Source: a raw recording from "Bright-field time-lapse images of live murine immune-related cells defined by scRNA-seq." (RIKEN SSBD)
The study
Single live mouse cells were filmed without labels, then isolated by an automated cell picker and profiled by single-cell RNA sequencing, which gave each cell its type. One set covers three cell lines (T cell, leukemia, hematopoietic progenitor), the other primary blood CD4+ T, CD8+ T and B cells.

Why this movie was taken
It is one of many recordings in a collection pairing each cell's appearance over time with its sequencing-defined type; it was not chosen for a particular event. This cell was assigned to the T cell line; the three lines were apparently imaged as a mixture (inferred from the file name). Single panel, greyscale transmitted light, Nikon Ti2-E, 20x objective, one focal plane. Grey level is optical contrast and depends on focus; there is no reporter. 30 frames, 1 min apart, 0 to 29 min. Field 32 x 32 µm, enlarged 4x from 100 x 100 pixels (0.08 µm per pixel as shown), so fine detail is limited by the original 0.32 µm pixels. Fixed contrast; no frames dropped or averaged. The crop appears re-centred on the cell, so travel cannot be measured. No treatment or stimulus is recorded; medium, temperature and substrate are unknown.

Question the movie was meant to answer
What do the outline, size and internal texture of a single live T-line cell look like over 29 min, and do they change?

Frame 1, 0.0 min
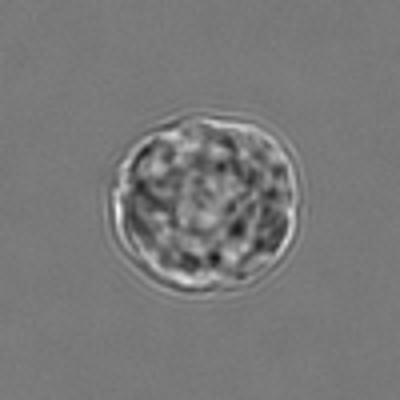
A single cell of a mouse T-cell line is resting as a nearly round body about 14 µm across. That is large beside resting blood T cells, usually 6-8 µm, and fits a cycling line, which keeps a bulky cytoplasm for growth. A lymphocyte's outline reflects the balance between its contractile actomyosin cortex, which pulls the membrane round, and local actin growth or cortical weakening, which pushes out ruffles or blebs. Inside, a large nucleus normally sits among mitochondria, vesicles and lysosomes that motors shuttle along microtubules.

Without labels, refractive index and focus create the contrast, so no organelle can be named with certainty. The cell's edge is continuous and sharp, with only slight flattening and shallow undulations, and it shows no leading edge or uropod, so the cell is not polarised for crawling. Coarse granules, probably mitochondria and vesicles, crowd the periphery around a smoother, paler central area that may be the nucleus, though its border is unclear. The intact margin and richly textured interior suggest a living cell, and I see neither large blebs nor a cleavage furrow.

With no recorded stimulus, the film probes baseline behaviour: whether this cortex stays round, and how quickly the contents rearrange, over 29 minutes.

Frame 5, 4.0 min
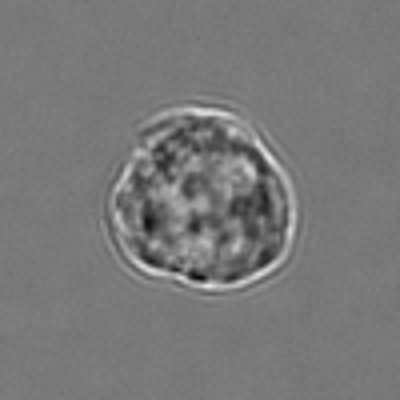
The cell is reshaping its cortex locally while keeping its overall size, so the near-round outline of the first frame was a passing state. Over the first three minutes the margin goes from rounded to more angular. Between 3 and 4 minutes, one side pushes out a low, smooth cap that ends in a thin lip overhanging a notch, and a shallow indentation lies on the roughly opposite side. The cap could be an actin-driven ruffle seen edge-on, or a broad bleb where the membrane yielded to internal pressure. The thin lip slightly favours a ruffle, but one frame cannot settle it. I see no lasting front or uropod.

The granules rearrange so much each minute that none can be followed with confidence. Motor transport, cortical flow and rolling of a loosely attached cell could all contribute, and shifting focus adds to the apparent change. The paler centre is now irregular and interrupted by dark granules, which weakens its reading as the nucleus.

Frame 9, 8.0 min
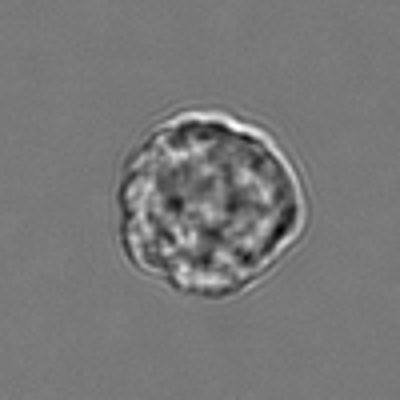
The cell keeps remodelling its cortex without settling on a front. The lipped cap seen at 4 minutes is gone as a distinct structure a minute later, when the body is oval with one long, flattened flank. The outline then becomes rounder, then angular, and by 8 minutes several shallow lobes scallop one side while the opposite side carries a blunt corner. Such short-lived bumps fit local bursts of actin assembly or small blebs pulled back by myosin. Rolling could also bring different contours into profile, and one-minute sampling cannot separate these. The scalloped edge also loses its bright rim, so it may sit at a different height.

The cell stays about 14-15 µm across, which argues against swelling or shrinkage and suggests the cortex is redistributing a roughly constant volume. A smooth disc about 5 µm wide appears centrally at 5 minutes but is unrecognisable at 6, too brief to be identified as the nucleus. The granules still cannot be followed between frames.

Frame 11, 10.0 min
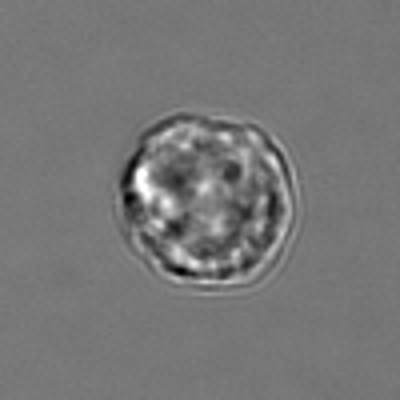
The cell pulls its outline back toward round, again without building a front. The blunt corner at 8 minutes is gone by 9, when small notches and a low shoulder interrupt the margin. By 10 minutes those have largely smoothed out too, leaving only shallow facets and a slight dent. Rounding within a minute or two fits cortical tension, maintained by myosin, drawing in small ruffles or blebs, although rolling could also carry them out of profile. The diameter is now nearer 14 µm, but the difference is too small, and too sensitive to focus, to show volume loss.

Inside, coarse granules line much of the periphery around a smoother zone roughly 8-9 µm wide. This revives the possibility of a large nucleus with a thin shell of cytoplasm. A round dark spot about 1.5 µm wide within it could be a nucleolus or an overlying vesicle. The rim contrast has also changed, so a shift in focal height may have exposed this layout; only persistence would strengthen the nuclear reading.

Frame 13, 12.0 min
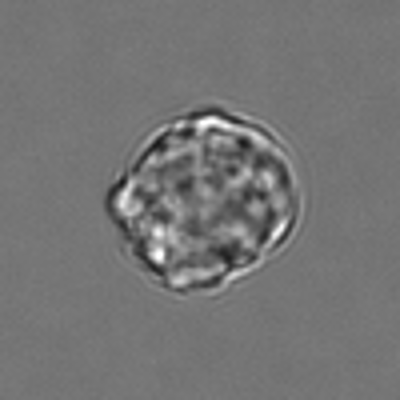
The cell resumes pushing out its margin, so the rounding at 10 minutes was a pause rather than a settled state. By 11 minutes it has stretched to about 13 by 16 µm, with a smooth, shallow lobe bounded by a notch and, on the roughly opposite side, a thin, granule-poor crescent outside the granules. A minute later the elongation has partly relaxed, and these have given way to a blunt knob about 3 µm wide at its base, a low, broad lobe nearby and a slight peak elsewhere. Organelle-poor margins are expected both where actin assembles into a ruffle and where a bleb fills with cytosol; the rounded knob leans toward a bleb, but rolling could also bring it into profile. With bumps at several sites, the cell still has no single front.

The neat ring of granules seen at 10 minutes breaks up at 11, although the central region stays less textured than the periphery through 12. A smaller dark spot at 12 lies near the earlier one's position, but it cannot be traced through 11 minutes, so the nuclear and nucleolar readings remain unconfirmed.

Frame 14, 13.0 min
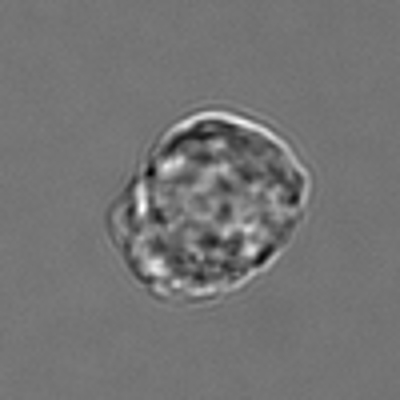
The cell's bulging flank becomes broader and lower. Where the blunt knob stood, a shallow lobe now runs about 6-7 µm along the margin, with a pale, granule-poor outer edge and a short, straight bright band separating part of it from the granular body. A bleb widening as membrane peels from the cortex could do this, the band then perhaps marking the old cortex or a fold at its base. But so flat and faint a lobe fits a thin actin-driven ruffle equally well, which weakens the earlier lean toward a bleb. Rolling could also have brought a different bulge into profile.

Elsewhere the slight peak has smoothed into an arc, while a small corner projects on the flank roughly opposite the lobe. The body is again mildly elongated, about 13 by 16 µm, as it was at 11 minutes, yet still has no clear single front.

The granules are again rearranged, and the centre remains mottled, so the nucleus is no easier to identify.

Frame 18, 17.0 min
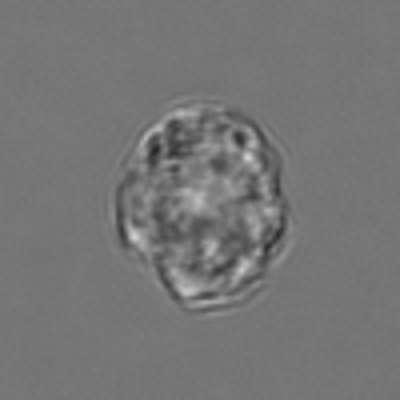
The cell now stays elongated, about 14 by 16 µm, and repeatedly draws one end into a point or cap. At 14 minutes the flank lobe has become a granule-filled shoulder beside a sharp notch. If it is the same lobe, organelles have entered it, which favours cytoplasm flowing into a bulge over a thin ruffle. The notch is one-sided and gone a minute later, so it is not a cleavage furrow.

By 15 minutes the cell is lemon-shaped, with a pale tip. At 16 a point projects about a quarter-turn away, and at 17 a blunt, pale cap about 5-6 µm wide, set off by shoulders, stands almost exactly where the tip was at 15. This could be one site reused, one pole swinging away and back as the cell rolls, or independent protrusions. Weak, unstable polarity is therefore possible, but no front is established.

The whole cell also loses contrast from 15 to 17 minutes. Thin transparent objects nearly vanish at exact focus (PMC3928359), so its height relative to the focal plane has probably changed, and the tip and cap may look granule-poor partly for that reason. Dark spots about 1 µm wide, probably vesicles, cannot be matched between frames; the nucleus remains unidentified.

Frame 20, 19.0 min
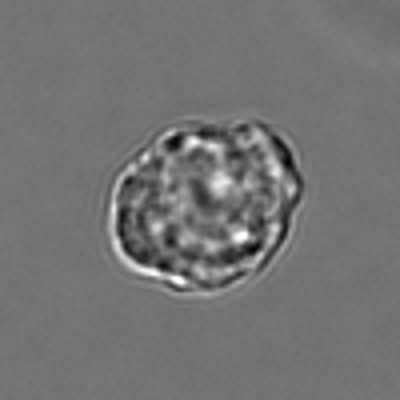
The cell throws out a broad new bulge and then narrows it rather than taking it all back, while its older pale cap flattens. At 18 minutes a broad cap, roughly 11 µm between notches, covers the end opposite the 17-minute cap, with a granule-poor crescent along one side. A bleb filling with cytosol or a wide actin ruffle could each produce it. A minute later a cap about 6-7 µm wide remains on that flank. It stands about 1 µm proud, ends in a small corner, and lies at one end of the cell's long axis, so the body is still elongated. Part of the bulge has therefore been drawn in, as myosin contraction could do, while the rest has held its place or advanced.

The earlier cap narrows to a rounded lobe at 18 minutes and leaves a low pale margin at 19, roughly in place. That sequence leans toward local extension and retraction over wholesale rolling, although tilting remains possible and the rim's contrast also shifts with focus or height. With bulges at opposite ends, the weak polarity suggested at 17 minutes gains no support.

The body stays about 13-16 µm across, without clear volume change. The mottled interior still shows no identifiable nucleus.

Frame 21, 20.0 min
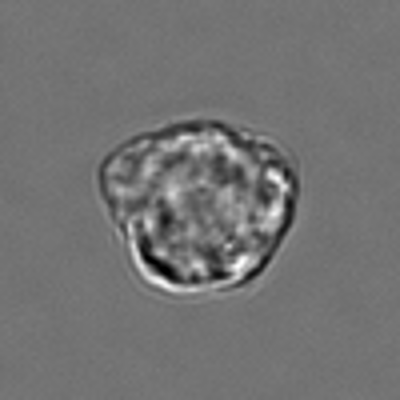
The cell pushes out another broad lobe while drawing in the remains of its earlier bulges. On a flank that was a smooth arc at 19 minutes, a shoulder about 7-8 µm wide now projects up to about 2 µm beyond the body, bounded at one end by a distinct notch. Its mottled interior suggests that cytoplasm with organelles fills it, favouring a bulge driven by internal pressure over a thin actin ruffle. The lobe's dark rim differs from the bright rim beyond the notch, so it probably sits at another height, and rolling could have brought it into profile.

The narrowed cap of 19 minutes has sunk to a slight shoulder with a thin double edge, perhaps a collapsing fold, and the low pale margin has smoothed away, as expected if cortical tension pulled them in. Activity has again shifted site, so no front is established. The body, about 14 by 16 µm, shows no clear volume change. A smoother centre has returned, but without a nuclear border.

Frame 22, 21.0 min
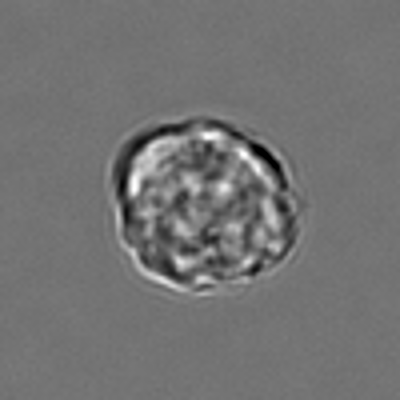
The cell takes back its newest lobe within a minute and returns to a nearly round body, about 14 by 15 µm. The shoulder that stood about 2 µm out at 20 minutes is now a smooth arc, and its sharp notch has softened to a slight kink. Known bleb retractions, in which actin and myosin reassemble under the membrane and pull it in, take tens of seconds to a couple of minutes, so this speed fits the pressure-driven bulge suggested earlier. Rolling could still have carried the lobe out of profile.

Just inside the arc lies a paler, granule-poor crescent, perhaps cytosol left by the retreating lobe. But strong dark-bright rim pairs now mark this side and another flank, so focus or tilt could create it. On the opposite flank a low lobe, roughly 5-6 µm long, begins at a small notch, so the margin is quieter but not still.

The smoother centre has become mottled again, giving no support to a nuclear reading.

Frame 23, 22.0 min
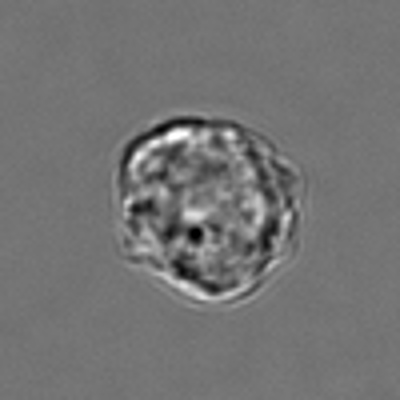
The cell is active at its margin again after the brief rounding at 21 minutes. Along the flank where a low lobe began beside a notch, a pale, granule-poor crescent about 2 µm deep now lies outside a dark inner contour. Membrane lifting off the cortex could leave such a double edge, but the fine lines within the crescent fit a folded, actin-driven ruffle at least as well. Tilting could also bring a fold into profile, since the strong rim contrast here has gone.

Across the body, a small pale corner projects beside a straightened margin that leads to a blunt angle. With several sites active at once, the cell still has no single front, and at about 15 µm across it shows no clear volume change.

Inside, a sharp, round dark spot about 1.2 µm wide has come into view, probably a vesicle or lipid droplet carried or rolled into focus. The smoother area beside it has no nuclear border.

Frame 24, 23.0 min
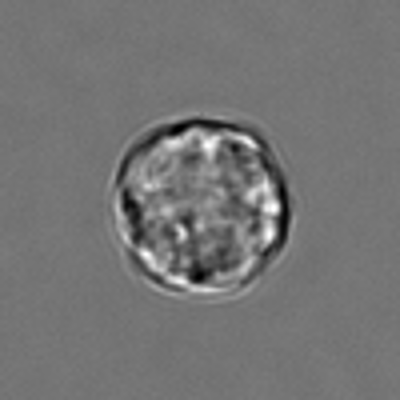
The cell draws its active margins back in within a minute and comes close to its roundest shape so far, about 14 µm across. The pale crescent and double edge seen at 22 minutes are replaced by one continuous rim, and the corner and blunt angle across the body have become smooth arcs; only a faint shoulder and shallow facets remain. Simultaneous smoothing at separate sites fits cortical tension, probably maintained by myosin, acting around the whole cell. It does not tell us whether the crescent was a ruffle or a bleb, since either can collapse this fast. Tilting or a focal shift could also hide a fold, because rim contrast has strengthened again. The slightly smaller outline is not evidence of volume loss.

The sharp dark spot is gone. A small bright crescent lies about 1 µm from its position, possibly the same droplet at another focal height, but this cannot be confirmed. Coarse granules again concentrate near the periphery around a lower-contrast centre, still without a nuclear border.

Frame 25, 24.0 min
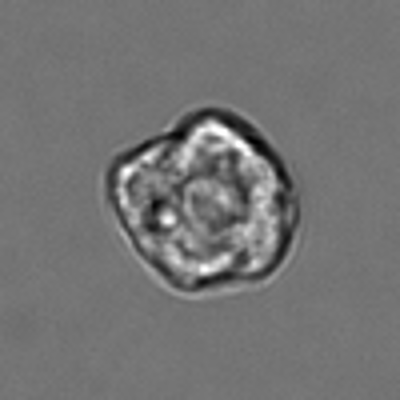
The cell abandons its near-round shape within a minute, so the smoothing at 23 minutes was another brief pause. Its outline is now roughly five-sided and about 15 µm across. A dent separates a broad, rounded peak from a blunt corner, one flank has straightened, and the margin opposite the peak is slightly indented. Bulging and flattening together, without clear volume change, fit uneven cortical tension: stiffer stretches draw inward while weaker ones yield to pressure. Actin-driven folds or rolling could also contribute. A thin, pale fringe about 2 µm long lies outside the dark rim on another flank, possibly a small ruffle or bleb, and no single front has formed.

Inside, a sharp bright spot about 1.3 µm wide, with a dark edge, lies about 1.4 µm from the earlier bright crescent. This modestly strengthens the idea of one droplet or vesicle changing focal height. A pale-rimmed oval, 4-5 µm wide, also appears centrally, resembling the brief disc at 5 minutes. It could be part of the nucleus, a vacuole or a surface fold, and it is small for the whole nucleus of such a cell.

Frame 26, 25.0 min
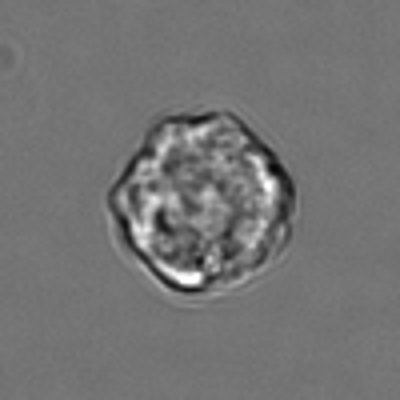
The cell keeps redistributing its surface while holding its size at about 15 µm. The dent beside the broad peak has filled into a low shoulder, the peak has shrunk to a small corner, and a more pointed corner now projects from the neighbouring flank. Opposite the peak, the indented margin has become a convex arc about 8 µm long with a faint, poorly contrasted rim. Cytosol pushing out a slack stretch of cortex could fill it, but a thin ruffle or a change in height is equally possible. The pale fringe persists about 2 µm farther along the margin, so it may be a single fold or small bleb that has slid or been carried there by tilting.

Inside, the bright spot is gone, but a dark comma remains close to its dark edge. That fits the same vesicle or droplet at another focal height and argues weakly against extensive rolling. The central oval has dissolved into mottling, which makes it less likely to have been a stable nuclear border.

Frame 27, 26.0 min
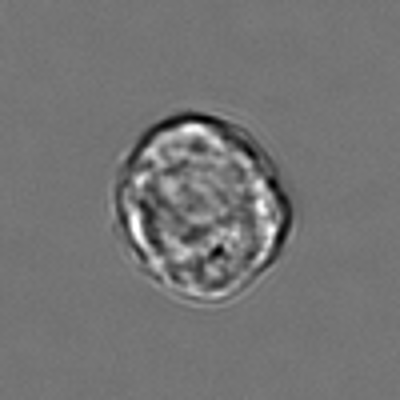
The cell pulls most of its corners back into a smoother oval, about 14 by 15 µm, without visible loss of size. The low shoulder and small corner have merged into one dome, and the pointed corner on the neighbouring flank has become an arc, as cortical tension would do. A blunt angle now projects roughly opposite that arc, and a thin, granule-free fringe about 5 µm long lies outside the dark rim beside the dome. It could be a low ruffle or membrane lifted off the cortex. The earlier fringe is gone, so either surface folds turned over within a minute or the cell tilted; the changed distribution of rim contrast makes tilt plausible.

The dark comma cannot be matched to the sharp dark spot now nearly 5 µm away, which weakens the single-droplet reading and the argument against rolling. A smoother central zone, about 7 µm wide, returns inside the peripheral granules. Its recurrence fits a large nucleus, but no continuous border confirms one.

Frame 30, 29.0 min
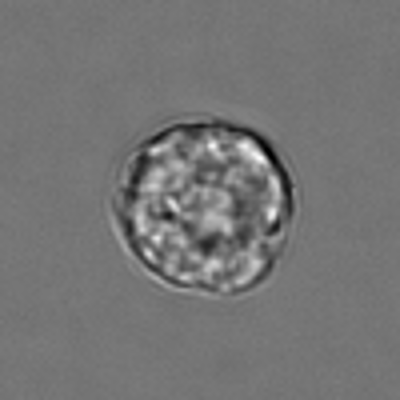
The cell keeps remodelling its cortex to the end, then rounds up again to about 14 µm. At 27 minutes a pale lobe about 4 µm wide sits outside a short dark-bright bar, perhaps the old cortex or a fold. By 28 the margin there is a granular corner, as if cytoplasm filled a bleb, and by 29 it is a smooth arc, fitting myosin-driven retraction. Rolling could mimic this sequence.

On another flank, a notch at 28 minutes stays in roughly the same place and is more distinct at 29, bounding a low lobe. It is one-sided, so probably a membrane fold rather than a cleavage furrow.

The smoother centre persists from 26 into 27 minutes, when it is at its smoothest of the film; surviving a minute modestly favours a large nucleus. A pale disc about 4 µm wide appears centrally at 28 and survives as a ragged patch at 29. It may be a nuclear region or a vacuole, but looks small for the whole nucleus.

Over 29 minutes, this cell keeps its size and intact margin, while outline and texture change every minute without lasting polarity or visible division. Its edge, mostly bright-rimmed at first, is now mostly dark-rimmed, so the early and late interiors were probably seen at different heights.

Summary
This T-line cell behaves as a living, unattached-looking lymphocyte whose outline is a running contest. Its contractile cortex probably draws the surface round, while internal pressure or local actin assembly pushes lobes out. It begins nearly round, about 14 µm across (0 min), and pushes out a lipped cap by 4 min. After rounding at 10 min, it stretches at 11, forms a blunt knob and a low lobe at 12, then stays mildly elongated in most frames until about 20 min, with points or caps on changing flanks, though the same site is used at 15 and 17. A broad cap, about 11 µm wide at 18 min, narrows to 6-7 µm at 19 and sinks to a slight shoulder by 20. A new shoulder projecting up to about 2 µm at 20 min is mostly gone by 21. The cell is at its roundest at 23 min, five-sided at 24, and near-round again, with a one-sided notch, at 29. Its granules, probably mitochondria and vesicles, rearrange too much between frames to follow. Rolling, tilt and focus could produce part of these changes.

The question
The movie answers this partly. The outline clearly changes: compare 0, 13, 20, 23 and 29 min, which alternate between near-round and lobed without a lasting front, uropod or cleavage furrow. Three other cells of this line in the collection also stay near-round, whereas a leukemia-line cell carries a persistent tail and a changing, ruffled opposite end, so such polarity would have been visible. Projected size changes little: the mean diameter stays about 14-15 µm, the long axis reaches 16-16.5 µm (13, 17 and 19 min), and there is no progressive swelling or shrinkage, although one focal plane cannot measure volume. The internal texture stays coarsely granular, but its pattern is as different after one minute as after many. Turning flat in the image plane cannot account for this by itself; organelle movement, out-of-plane rolling and changing height remain possible. Height matters here: the rim goes from mostly bright to mostly dark, with the weakest contrast around 15-17 min, so early and late textures probably show different levels of the cell. The nucleus is never securely identified. A handful of cells cannot show what is typical of the line.

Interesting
1. The cell repeatedly bulges and rounds again (near-round at 2, 10, 23 and 29 min). Steady cortical tension may suffice: in other work, human blood T cells released from a pipette regain a round shape in 1-2 min, activated ones in 3-5 min (PMC10225623). Tension that fluctuates around the whole cell is the alternative. I am confident of the shape changes, but unsure of the cause and of any rhythm. Imaging every few seconds with actin and myosin reporters, with and without blebbistatin, would test this.

2. Pale lobes are twice followed by granular bulges nearby (13-14 and 27-28 min). Organelles may flow into blebs after cytosol does. Confidence is low to moderate, because rolling, or a change in height that brings granules into contrast, could mimic it. Membrane, actin and mitochondrial labels in fast z-stacks would separate a bleb from a ruffle and reveal rotation.

3. The centre is usually less textured than the periphery, and a smoother zone about 7-9 µm wide recurs (10, 26 and 27 min, partly at 20), whereas smaller discs, about 4-5 µm, appear at 5, 24 and 28 min. The first may be a large nucleus and the second a nuclear region, vacuole or surface fold. Confidence is low. A live DNA dye with z-stacks would distinguish them.

